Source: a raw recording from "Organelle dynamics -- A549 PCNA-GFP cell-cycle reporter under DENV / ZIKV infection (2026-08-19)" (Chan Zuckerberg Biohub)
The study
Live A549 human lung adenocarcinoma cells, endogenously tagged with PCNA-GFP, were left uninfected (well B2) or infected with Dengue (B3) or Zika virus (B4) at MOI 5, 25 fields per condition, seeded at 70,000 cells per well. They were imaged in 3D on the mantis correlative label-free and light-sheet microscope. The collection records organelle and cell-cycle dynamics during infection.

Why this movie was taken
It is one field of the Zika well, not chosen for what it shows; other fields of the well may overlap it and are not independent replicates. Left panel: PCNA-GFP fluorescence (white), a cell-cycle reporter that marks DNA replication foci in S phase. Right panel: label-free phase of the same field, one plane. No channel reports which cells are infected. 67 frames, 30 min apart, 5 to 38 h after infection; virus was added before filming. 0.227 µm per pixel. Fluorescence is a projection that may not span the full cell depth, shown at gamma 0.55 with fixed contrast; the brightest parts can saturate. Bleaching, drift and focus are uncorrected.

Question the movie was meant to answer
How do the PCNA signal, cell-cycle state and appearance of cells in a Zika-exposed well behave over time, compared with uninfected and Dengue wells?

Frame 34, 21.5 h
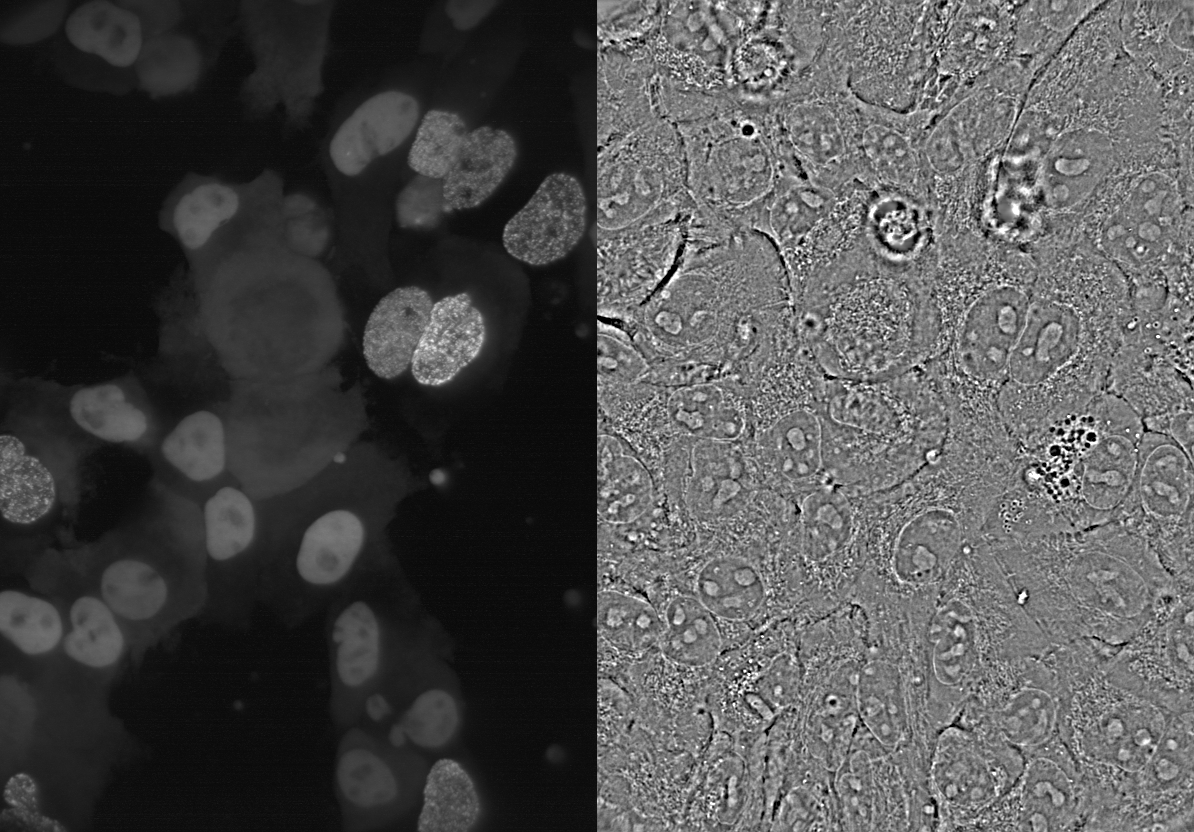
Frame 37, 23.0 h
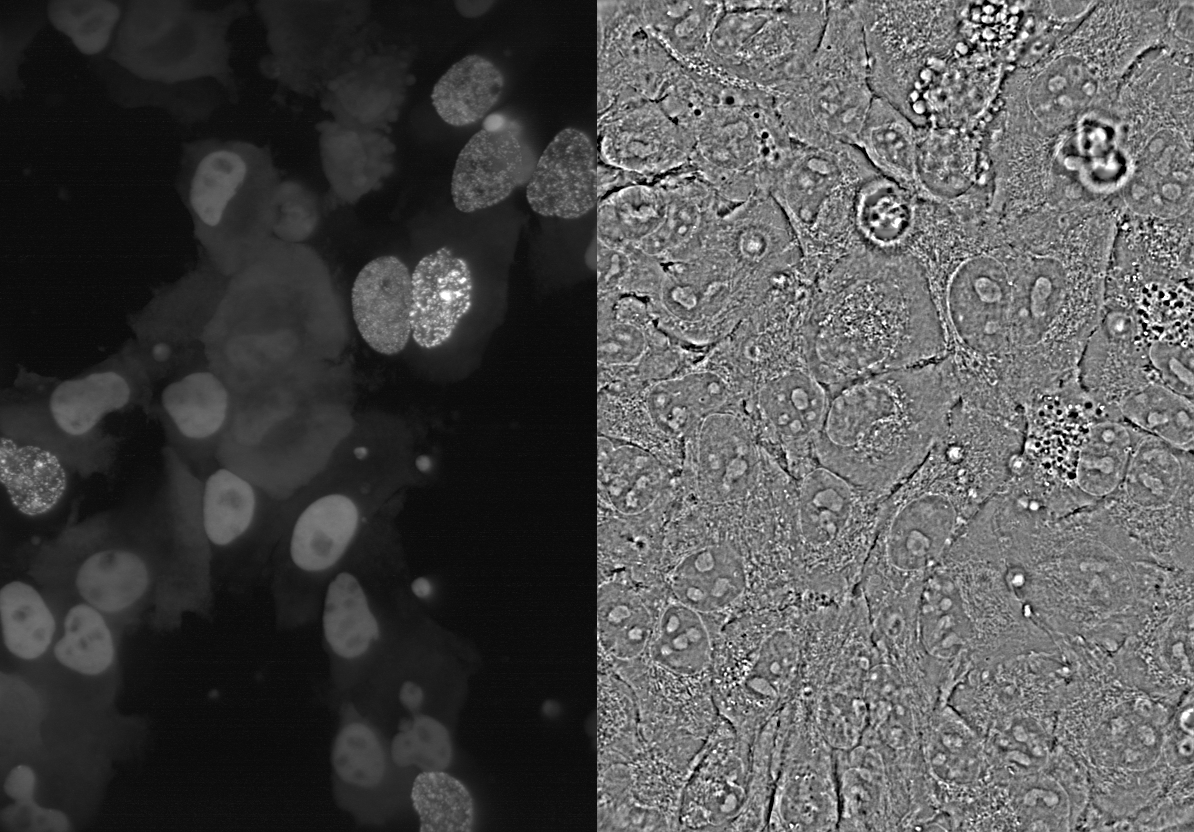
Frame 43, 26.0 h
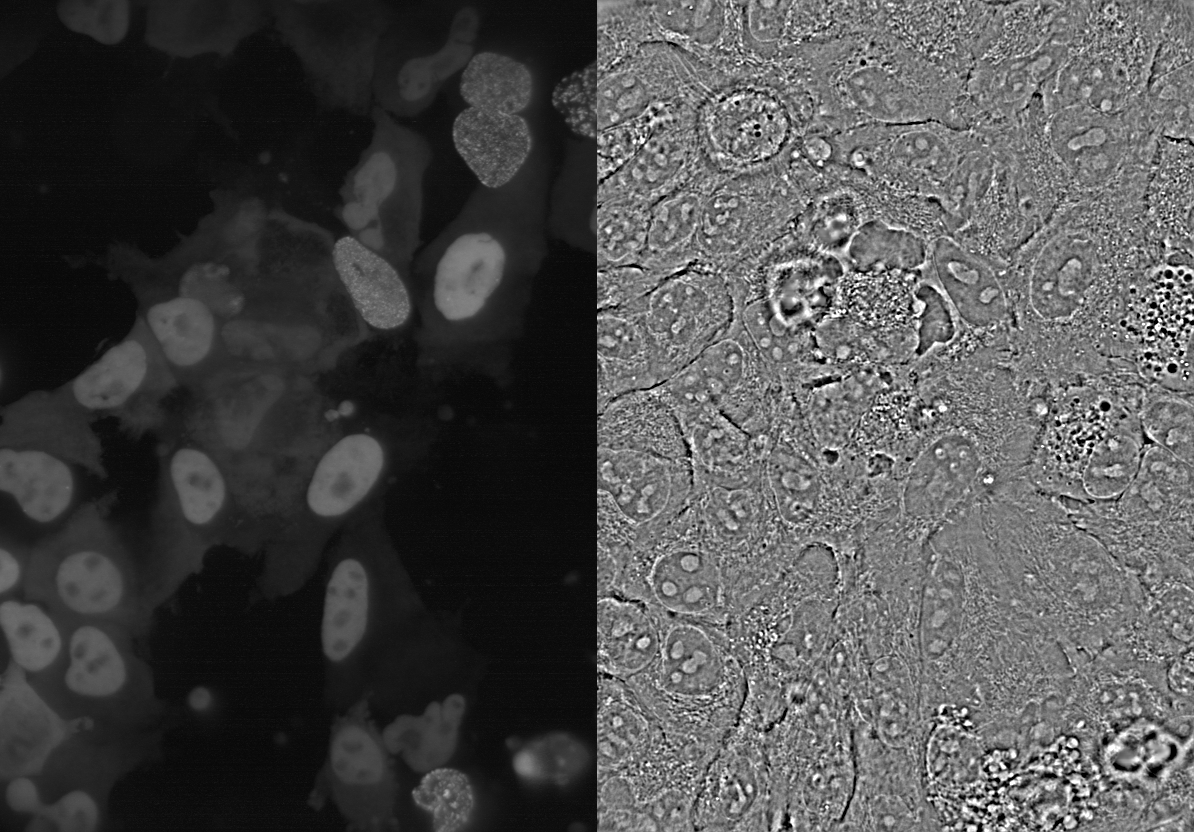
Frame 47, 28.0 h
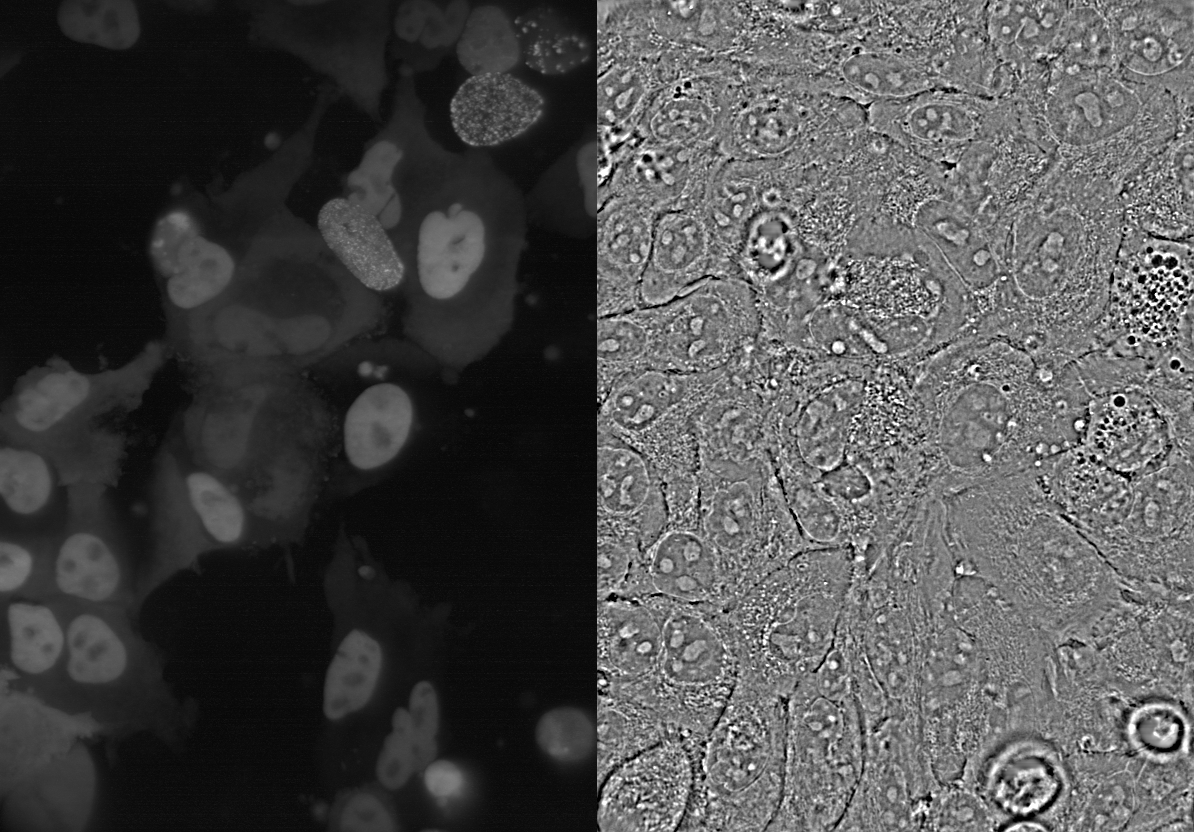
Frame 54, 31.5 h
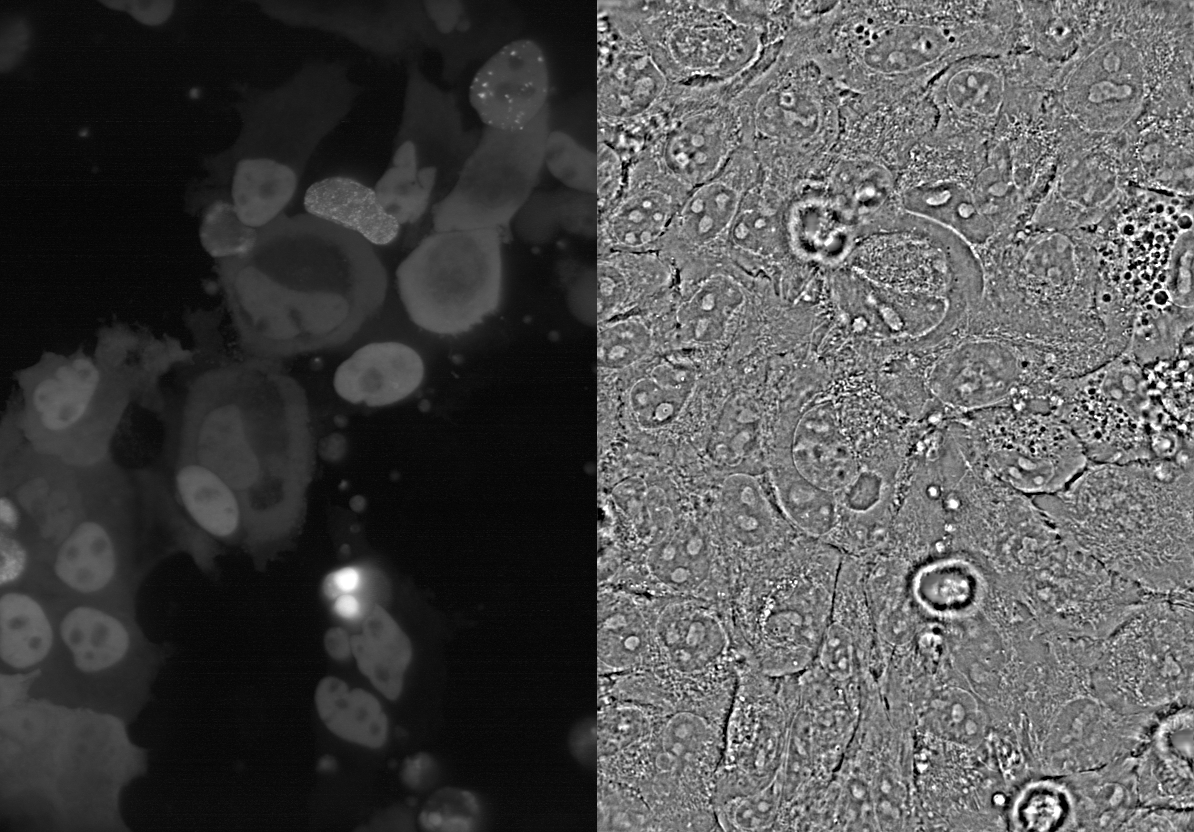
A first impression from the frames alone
A large granular PCNA-excluding compartment takes the cell centre soon after mitosis and bends both sister nuclei into crescents. Frames: within about 0.5-1 h of separation the upper sister has a round central zone darker in PCNA and densely granular in phase. Faint nuclei appear beside it, and by 29.5-31.5 h both sisters have sharp zones with nuclei curved alongside. Other divisions here, including other slow-refilling daughters, do not show this. Prior notes cite Zika replication vesicles clustering beside A549 nuclei [PMC13288479]. Inference: the zone may have been present but dispersed in the mother and gathered at the centrosome-Golgi region as the daughters reassembled their interphase organisation, so the nucleus re-formed around an occupied centre. Division may thus partition an assembled viral organelle between both daughters. Aggresomes, collapsed ER or Golgi, or lysosome crowding are alternatives.

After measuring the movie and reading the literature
Granular mass beside both bent daughter nuclei
In a Zika-exposed well, one unusually large cell divided and both daughters soon held a grainy lump beside a nucleus with a curved or flattened side; the lump looks like the known Zika replication compartment, but this is a single division and nothing in the movie shows that the cell was infected or that the lump is viral.

What cannot be tested comes first: no channel marks virus, ER, Golgi, centrosome or lysosomes, only one phase plane is given, and infection of this cell is unknown. The finding rests on 1 of 10 divisions viewed by eye: 1 of 6 in Zika fields, 0 of 2 in dengue, 0 of 2 in uninfected. These numbers cannot show a Zika effect.

Within that division the structure is real. A large cell flattens at 19.5 h and has split by 20.5 h. At 21.5 h the upper daughter shows a round granular, PCNA-dim area, which may at first include the forming nucleus; the lower has a smaller patch. Both are sharp from about 28.5 h. The zone was dimmer than cytoplasm in 13 of 16 hand-placed measurements and not in 3; its phase texture exceeded cytoplasm in 12 of 16 and nucleus in 13 of 16. The upper zone covers 202-247 um2 and is compact; its nucleus caps it with a concave face. The lower nucleus is only flattened or indented, and that cell fragments by about 33.5 h. The projection could exaggerate shape and reduce contrast, but the single-plane phase shows the same boundary.

The claim that the compartment appears after division is too strong. The mother already had a one-sided granular field, more textured than distant cytoplasm in 3 of 4 frames; however, it showed no consistent PCNA dimming, so it may not be the same compartment. Compaction after mitosis is inferred. Visibility also depends on PCNA staying in the daughters' cytoplasm; a like mass in a dark cell would be missed.

Bent nuclei are not specific: an uninfected multilobed cell curves round a granular mass, an uninfected division yields lobed, ring-like nuclei, and nuclei in a binucleate cell in another Zika field become notched without dividing. So division is not needed for notching, and virus is not needed for odd shapes.

The known one-sided Zika replication cluster in A549 cells (PMC13288479, opened in passages) is the best match, about 45%; exaggerated organelle gathering in a very large cell is about 30%. What is left as new is a live view of two daughters of one division. Whether a viral compartment was shared between them, and whether it moulds the nuclei, is untested.

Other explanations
1. Non-viral post-mitotic gathering of organelles at the centrosome, exaggerated in a very large, probably polyploid cell: about 30%. For: very large mother nucleus (among the largest objects in frames 20 and 28, merging not excluded); uninfected multilobed cell curved round a coarse granular mass; uninfected division with lobed, ring-like nuclei. Against: the one normal uninfected division seen regained nuclear PCNA in about an hour with no zone, but that mother was not matched for size.
2. Non-viral aggresome, collapsed ER or vacuolating death: about 15%. For: vacuoles, death of the lower daughter. Against: upper zone persists to 34 h. It overlaps with the viral reading, since Zika clusters are themselves aggresome-like.
3. Overlying cell or debris: about 5%. For: debris is close and depth is not seen. Against: present in both sisters, keeps its place beside the nucleus for about 12 h, and is bounded in phase too.
4. PCNA-poor region of the nucleus: about 5%. For: one rim encloses both; at 21.5 h the round dim area may include the nucleus, and in the neighbouring 28.5 h division the dark disc is largely nucleus. Against: late frames show a phase line between granular zone and nucleoli-bearing nucleus.
Projection: a projection can make a tilted or overlapped nucleus look crescent and lowers contrast, so shape and the two-fold dimming are not 3D measurements. It is unlikely to be the sole cause, as the single-plane phase independently shows the boundary. Gamma is monotonic and does not create borders; ratios depend on an assumed black level.

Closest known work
Nearest, opened in passages: PMC13288479: ZIKV and WNV replication vesicles cluster on one side of the A549 nucleus at the microtubule-organising centre, aggresome-like, with vimentin cage and a microtubule cage round vesicles and nucleus. Same: virus, cell line, position, hours. Left as new: following both daughters of one division live; nothing more.
PMC10754076, opened in passages: live imaging of Zika ER clusters merging and converging beside the nucleus. Differs: no division in the passages read; full text not read, and my word search was unreliable.
PMC13517270, opened in passages: Zika compartment beside the nucleus, toroidal with a central centrosome; NS3 alone builds a similar one. Differs: no live division in the passages read.
PMC1750924, abstract only: aggresomes pass to one daughter. Differs: both daughters have a zone here.
PMC8435300, abstract only: Zika factories of deranged ER in glioblastoma cells.
Kidney-shaped nuclei beside Zika factories are remembered but not found in searches: a lead only.

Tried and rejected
Automatic nucleus segmentation failed and two zone masks leaked; hand outlines replaced them. Field-wide nuclear solidity gave low values in every well from touching nuclei and filled cytoplasm, so it does not support a Zika effect. The 28.5 h neighbour was tested as a second example and rejected: dark disc mostly nucleus. The 22.5 h division gave long, lobed nuclei without a clear zone. Dengue daughters had only weak, passing dim areas. Literature 'no match' results are not evidence of absence. In my first version I said most cells in the well lack a zone; I did not count them, and cells with dark cytoplasm could hide one, so that is withdrawn.

